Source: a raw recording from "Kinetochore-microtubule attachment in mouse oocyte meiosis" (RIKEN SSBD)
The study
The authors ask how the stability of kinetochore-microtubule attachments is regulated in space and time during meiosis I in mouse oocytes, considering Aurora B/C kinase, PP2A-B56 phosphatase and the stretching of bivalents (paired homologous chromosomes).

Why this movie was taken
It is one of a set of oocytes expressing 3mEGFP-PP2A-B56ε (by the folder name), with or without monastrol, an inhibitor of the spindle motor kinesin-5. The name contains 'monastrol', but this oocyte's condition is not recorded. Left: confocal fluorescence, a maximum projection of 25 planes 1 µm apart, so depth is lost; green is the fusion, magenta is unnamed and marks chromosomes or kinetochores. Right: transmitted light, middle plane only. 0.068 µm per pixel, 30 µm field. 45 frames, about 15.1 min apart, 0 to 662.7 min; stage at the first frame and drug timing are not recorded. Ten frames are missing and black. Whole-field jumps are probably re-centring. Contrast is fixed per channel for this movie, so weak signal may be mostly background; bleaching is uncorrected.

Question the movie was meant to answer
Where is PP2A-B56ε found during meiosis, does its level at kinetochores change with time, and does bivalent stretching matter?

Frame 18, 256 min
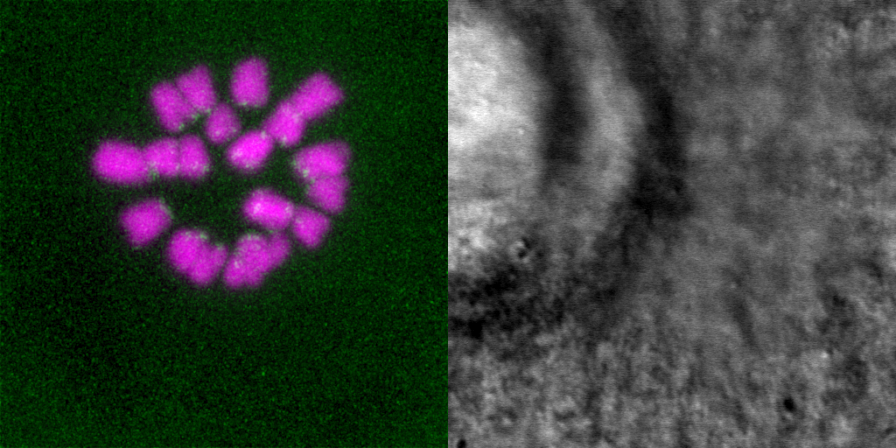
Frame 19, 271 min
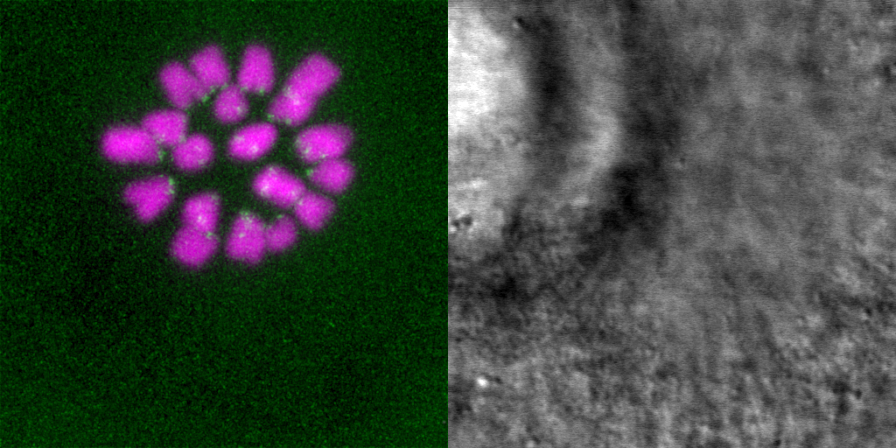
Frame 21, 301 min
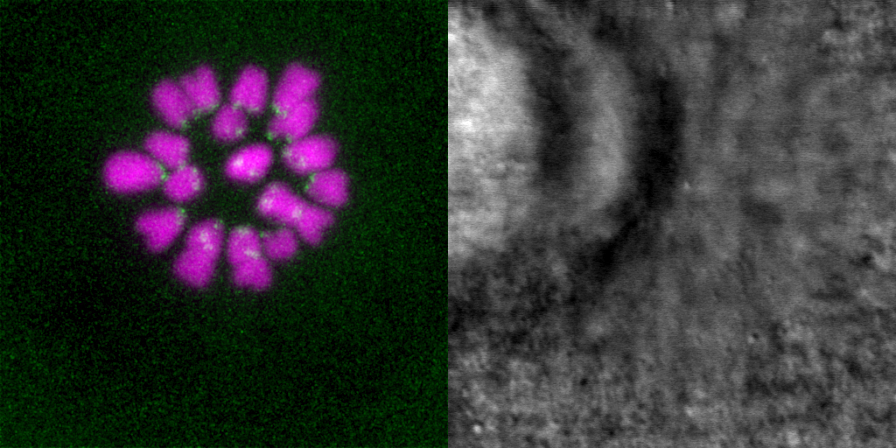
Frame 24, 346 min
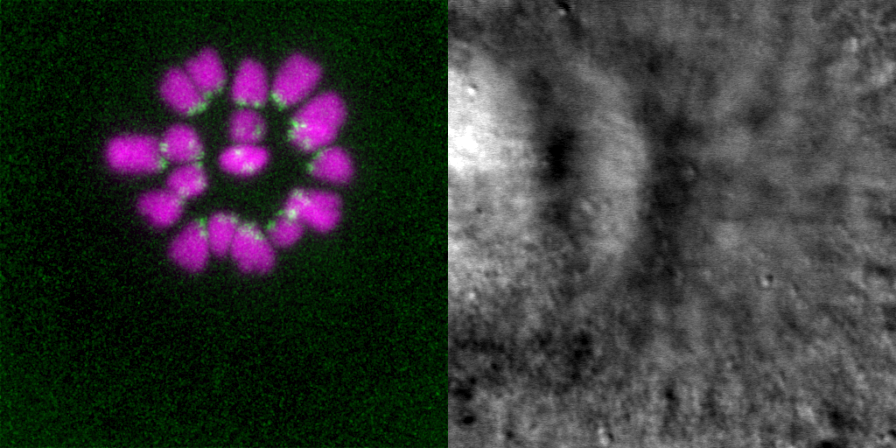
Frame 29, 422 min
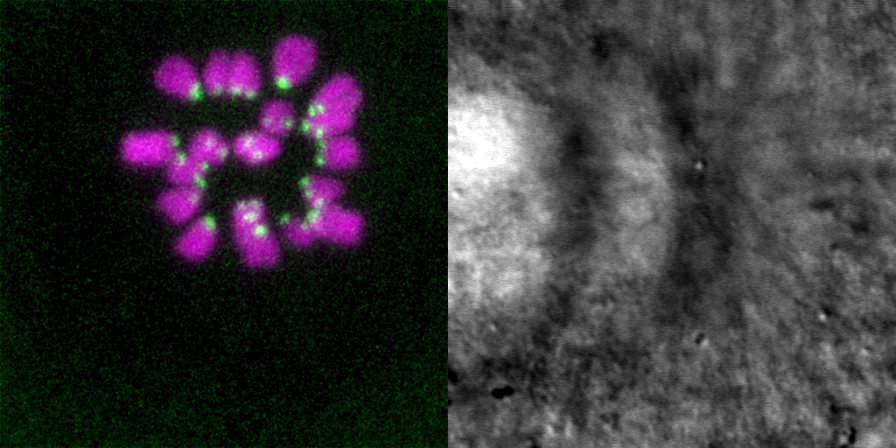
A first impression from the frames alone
PP2A-B56ε builds up for hours on compact bivalents, then levels off. Seen in frames: foci become clear at 211-256 min and strengthen through about 422-437 min while the bivalents stay compact and the diffuse signal falls; they gain little afterwards. Bleaching cannot create this rise. Inference: recruitment is timed, perhaps by rising CDK1 or by slow loading of receptors such as BubR1 or Sgo2, and then saturates. This suggests strong bipolar stretch is not needed, although pulling toward one pole may still create local tension. Treatment is inferred and the matched comparison is absent here.

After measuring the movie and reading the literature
Phosphatase builds up on unstretched egg chromosomes
In this mouse egg, and in two of three others from the set, a green-tagged phosphatase gathers for hours at spots on the paired chromosomes, in two of these three without the chromosomes lining up and stretching, as the abstract of the source study already reports; the fourth egg behaves differently.

Chromosome attachments in mouse oocytes are unstable early in meiosis I and stabilise hours later; the phosphatase PP2A-B56 is thought to help. The first reader saw its fusion accumulate on compact bivalents and then level off.

Tests needed to establish a cause could not be run: no movie removes microtubules, no kinetochore marker is named, treatment is unrecorded and bleaching has no control. One of four movies also contradicts the rise.

What is seen is a real accumulation in this oocyte. Foci above noise occur on 1 of 17 segmented chromosome objects at 136 min, 8 of 19 at 166 and 17 of 17 at 256, mostly facing the rosette centre. Their contrast grows to about 497 min while control peaks do not and diffuse green falls. Aspect ratio remains 1.33-1.46. A maximum projection loses depth and raises peak noise, but the off-chromosome control shares that bias, and clipping is absent until after 346 min. Neither readily explains the rise.

The plateau is weaker. Net foci gain 28% after 437 min, hold to about 600 and decline. Up to 45% touch the ceiling; mid-ranked foci follow the same curve, but bleaching is uncorrected. Saturated receptors are not shown.

The rise recurs in L17, another rosette, and in bipolar L8, so in three of four oocytes. L6 instead is brightest within half an hour of nuclear breakdown and fades, with spindle-associated green. It may be a different construct, but that is untested and it counts against.

Nuclear exclusion gives a better clock than my first estimate. Half-rise comes about 263 min after breakdown here, 271 in L17 and 233 in L8. In L8 this precedes alignment and elongation, so recruitment begins without stretching there too. But 50-to-90% takes 60 min in L8, against 90 and 151 in the rosettes: stretching could accelerate loading. Within oocytes, aspect ratio did not consistently predict focus brightness. Thus bipolar stretch is not required in two rosette oocytes; that it has no influence, or that poleward tension has none, is not established here.

The main conclusion is already in the source abstract: progressive recruitment through Cdk1-dependent BubR1 phosphorylation, independent of bivalent stretching. I could not open the paper. The nearest paper opened, PMC7072534, restates this and cautions that Cdk1 or Plk1 as the timer was not shown. Only the late decline is unmatched in what I read, and bleaching may explain it. This is a modest reproduction with a corrected plateau time, not a discovery.

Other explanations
1. Local poleward tension, not time, recruits the phosphatase: untested, as no opened movie lacks microtubules; fits inward foci in L14 and L17; about 12%. 
2. Stretching accelerates recruitment already begun by a timer: the faster late rise in L8 agrees; absence of an aspect-ratio relation within L8 disagrees; n=1 bipolar oocyte; about 20%, compatible with the main explanation. Peripheral bivalents in L8 have brighter foci in 4 of 12 frames (271-316 min, rho 0.48-0.70), when several are unaligned; this does not support stretch as the driver, but depth and attachment differ too. 
3. Continued synthesis of the fusion: diffuse green falls, which argues against it, but bleaching could hide synthesis; about 7%. 
4. Projection, crowding or focus drift: chromosome area stays 22,000-26,500 px and controls stay flat, though the 3D planes cannot be checked; about 4%. 
5. Display clipping: no clipped foci through 346 min, so it cannot make the early rise; it distorts the plateau. 
6. Plateau from bleaching balanced against recruitment instead of receptor saturation: about 50%. 
7. Sgo2 rather than BubR1 pool: not resolved; the source abstract names BubR1. 
8. L6 is a mislabelled or different construct: early kinetochore signal that fades plus spindle signal suggests it, but this is untested; it must count as a failed repeat.

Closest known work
Nearest opened paper: PMC7072534 (review, opened at passages). Same: says Yoshida 2015 suggest phosphorylated BubR1 and PP2A-B56 accumulate at kinetochores into metaphase I independently of tension. Differs: no new imaging seen in the passages; cautions that Cdk1/Plk1 as the timer was not yet shown. Left as new: only the late peak and decline in arrested rosettes, which is confounded. 
Source paper, Yoshida 2015 (no PMC copy found, not opened; abstract): same protein, dataset and conclusion. 
PMC7363986 (opened at passages): cites the CDK1-BubR1-PP2A stabilisation phase at 4-6 h; itself measures pS55-Hec1 in vitrified oocytes, not live B56. 
PMC12357305 (opened at passages): review of Sgo2 and BubR1 pools in mouse oocytes; no time course seen. 
PMC3816256 (opened at passages): Sgol2-PP2A in fixed metaphase I spreads; alternative receptor; no time course seen. 
PMC6398977 (not opened, search summary): B56 isoforms divided between centromere and kinetochore.

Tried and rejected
A slow median-filter measurement returned nothing; replaced by difference of Gaussians. Bleaching correction by diffuse green was rejected because the floor clips it. Absolute length by watershed failed as a stretch measure. My first breakdown times (105, 22, 60 min) were wrong by up to about 45 min; replaced using loss of nuclear exclusion, which removed the apparent near-identity of half-rise times. L8's half-rise is not evidence of recruitment under stretch, because it precedes alignment. Absolute levels are not compared between movies. Fixed peak counts after anaphase are unreliable in L6 and L8, and neighbouring cells enter L6 from about 392 min. Cannot be run: microtubule removal, kinetochore normalisation, 3D intensities, bleaching control.

